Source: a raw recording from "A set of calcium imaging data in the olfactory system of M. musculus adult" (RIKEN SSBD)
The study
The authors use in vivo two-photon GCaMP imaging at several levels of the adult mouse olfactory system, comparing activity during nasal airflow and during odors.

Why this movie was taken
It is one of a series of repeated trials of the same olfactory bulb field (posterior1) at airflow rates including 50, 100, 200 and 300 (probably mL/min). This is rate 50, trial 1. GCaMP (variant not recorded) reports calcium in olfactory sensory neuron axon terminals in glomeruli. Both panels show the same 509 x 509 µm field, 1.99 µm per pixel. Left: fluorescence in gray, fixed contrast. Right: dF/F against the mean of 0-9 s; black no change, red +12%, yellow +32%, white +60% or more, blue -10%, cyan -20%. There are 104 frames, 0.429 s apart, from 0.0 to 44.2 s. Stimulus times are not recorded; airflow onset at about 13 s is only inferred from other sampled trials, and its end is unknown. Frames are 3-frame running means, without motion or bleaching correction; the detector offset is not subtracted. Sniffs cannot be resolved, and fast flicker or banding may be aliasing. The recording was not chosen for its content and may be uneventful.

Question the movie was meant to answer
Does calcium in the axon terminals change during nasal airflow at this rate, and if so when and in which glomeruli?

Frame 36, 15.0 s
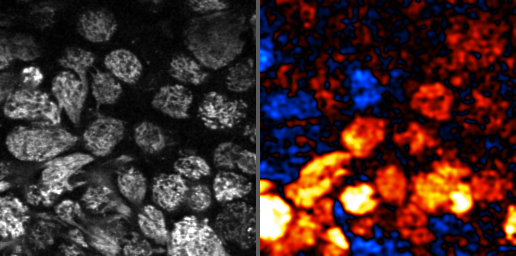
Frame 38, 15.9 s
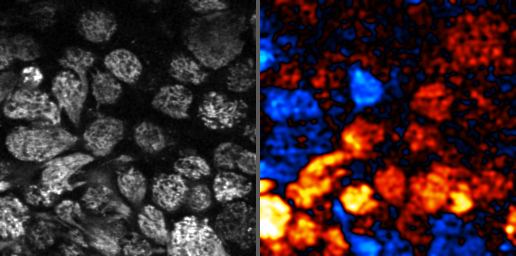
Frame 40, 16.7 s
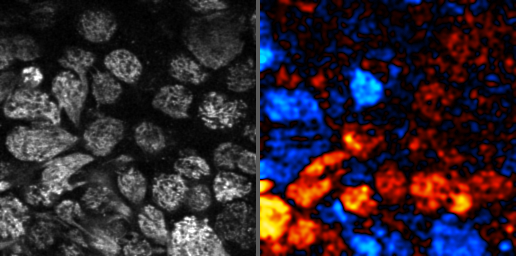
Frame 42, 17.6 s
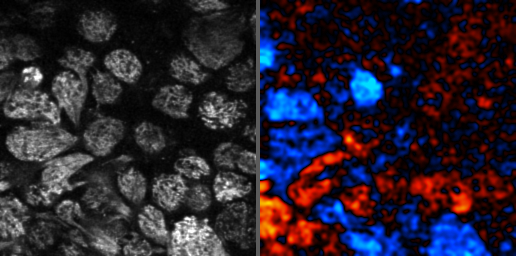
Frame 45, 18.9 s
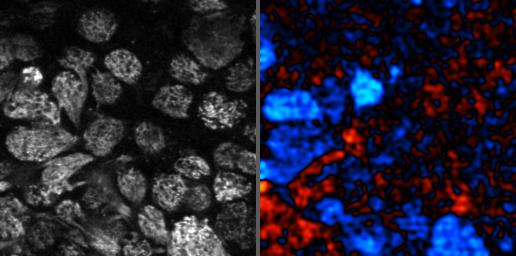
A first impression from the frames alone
Delayed suppression of selected axon terminals outlasts the excitation. Frames show that glomerulus-shaped falls begin at about 15 s, after the excitatory onset. They are deepest while excitation fades (17.6-23.6 s) and ease unevenly from about 25 s, near the probable end of flow. Established: GABA-B and D2 receptors on these axons can restrain calcium entry. Inference: feedback driven by the excited glomeruli would have to outlast its own drive by many seconds, so a loss of tonic sensory firing, or a tonic central brake set by the stimulus, deserves equal weight. Airflow is usually discussed as an excitatory input, so a lasting negative flow signal would add a second sign to the code.

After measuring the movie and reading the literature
Nasal airflow dims some smell-nerve endings
When air flows through a mouse's nose, three clusters of smell-nerve endings in one small brain field dim for many seconds in all six trials examined, while neighbouring clusters brighten, only briefly at the lowest flow rate; the cause is untested.

Nasal airflow is usually treated as an excitatory input to olfactory sensory neurons. In this field many glomeruli brighten, but a few go dark. The cause could not be tested: there is no stimulus trace, no trial without flow, no drug block and no recording in the nose.

What is seen is solid for three glomeruli. In the main movie the upper glomerulus falls 27%, the one below the small bright glomerulus 17% and the brightest 13% at 17-24 s, while three unresponsive ones change by -3 to +1%. After drift correction they stay below -10% at 20-24 s in 18 of 18 glomerulus-movies across six movies. Registration, simulated shifts, texture and dark rings exclude motion, focus and neuropil; the 3-frame mean cannot create a ten-second fall. Of 29 automatic segments, seven fall in all four rate-50 trials, five without an initial rise; two of these five lie within one glomerulus.

Two parts of the first reading need correcting. The oval glomerulus is not lastingly suppressed here; it eases in all five movies at rates 50 and 100 and is sustained only at rate 300. And the suppression is not clearly delayed: fitted onsets of 13.65-13.97 s lie within about half a second of the excitatory rise, and the fall then builds slowly.

"Outlasts the excitation" holds in 4 of 4 rate-50 trials, where mean excitation at 20-24 s is within 4% of zero. At rates 100 and 300 excitation mostly collapses near 24 s, probably the end of flow. Recovery begins at 22-26 s in 6 of 6 cases at those rates for the upper and brightest glomeruli and the one below the small bright glomerulus, but in only 7 of 12 at rate 50, where the upper one often eases earlier. So the fall lasts roughly as long as flow, not exactly.

Simple feedback from the imaged glomeruli is weakened, not excluded. Excitation rises seven-fold from rate 50 to 300 without deepening the upper glomerulus, but three others deepen 1.8- to 3.3-fold, in a single trial. I favour withdrawal of ongoing nasal input, by flow or by clean air removing a standing odour; a brake from outside the field fits the timing equally. A search for higher baseline fluctuation in suppressed glomeruli was negative, though insensitive.

The record reports no result and the source paper was not accessible. The nearest paper opened, PMC6768483, already reports mild suppression of dorsal sensory glomeruli during clean-air pressure changes; PMC7335155 reports inhibitory odour responses in sensory terminals. What remains is a sustained, repeatable, glomerulus-specific fall during flow, in one field of one animal: a new case of a known kind.

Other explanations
1. GABA-B or D2 presynaptic inhibition driven by the excited glomeruli in view (about 0.15). For: S2-S4 deepen with rate; suppressed segments lie somewhat nearer to strongly excited ones (median 173 um, n=5, against 243 um, n=13; not tested). Against: persists without imaged excitation in 4 of 4 rate-50 trials; S1 does not deepen with 7-fold more excitation. A slow, saturating brake with a long time constant would survive both objections. PMC7335155 describes GABA-B inhibition here as largely intraglomerular, citing McGann 2005.

2. A stimulus-set brake from glomeruli outside the field or centrifugal input (about 0.2). Same timing as the peripheral account; not separable here. Would need strict glomerulus selectivity and different rate dependence in S1 and S2-S4.

3. Motion, focus, bleaching or spill-over (below 0.03 for S1, S2, S4). Against: checks. Drift does explain part of the signal after about 30 s.

4. Haemodynamic absorption or pH effect on GCaMP (about 0.07, judgement). Sharp borders and unchanged neighbours argue against blood flow; pH not testable.

5. Post-excitatory undershoot. Real elsewhere: (69,210) and (151,221) rise and then dip in 4 of 4 rate-50 trials, and two excited glomeruli fall to -4 to -14% at 25-29 s in 4 of 4 rate-50 trials. S1, S2 and S4 show no rise at rate 50, so it is not their explanation, but it makes negative signals in this field more than one phenomenon.

Direct flow effect, odour washout, and cooling or drying are not separable within the best explanation.

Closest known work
Nearest, PMC6768483 (opened): GCaMP6f in sensory axons during clean-air flow and vacuum at several rates. Dorsal bulb 'only shows mild response suppression' to pressure change, and most lateral glomeruli respond below room-air breathing during clean air. Same: sensory terminals, odourless flow, negative changes. Differs: regional means of breathing-linked z-scores. Left as new: sustained falls below resting fluorescence in identified, repeatable glomeruli beside excited ones.

PMC7335155 (opened): inhibitory odour responses in sensory glomeruli, more easily detected than in cell bodies; GABA-B/D2 discussed. Differs: odours. It cites Inagaki 2020 on widespread inhibition in sensory neurons, which the searches did not return.

PMC8059884 (opened): occasional inhalation-linked falls in glomerular glutamate, attributed to clean air entering the nose. Differs: sensor on mitral/tufted dendrites, per inhalation.

PMC6597857 (opened): clean-air suppression in some tufted cells (21 of 231), i.e. bulb output.

PMC3027679 (opened): deodorised flow patterns rat bulb output; no terminal imaging. PMC7378796 (opened): sniff-locked sensory input; no sustained suppression in passages read.

PMC9352350, PMC7073388, PMC4585128 (opened): no airflow suppression in passages returned; PMC7073388 sets negative values to zero in its maps.

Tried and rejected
- Motion or focus artefact: rejected.
- Bleaching or drift: does not explain the falls; accepted for the late tail.
- Neuropil or gap change: dark rings change by -3.3 to +0.2 display units at rates 50 and 100, against -41 to -142 in S1, S2, S4 and S5; at rate 300 the rings near S4 and S5 rise by 4-5 units. Percent change in dark gaps is unreliable (baseline about 0.01).
- A true delay: not supported.
- Depth proportional to excitation: not supported for S1; S2-S4 do deepen.
- Recovery locked to flow end: 13 of 18 overall, 7 of 12 at rate 50, so the claim was narrowed.
- Tonic fluctuation: none found, insensitive test.
- Decay at flow-off, rate 300, as kinetic reference: fits scattered 0.25-5.2 s, not used. The similarity of S and excitation time constants at rate 50 is too loose to count.

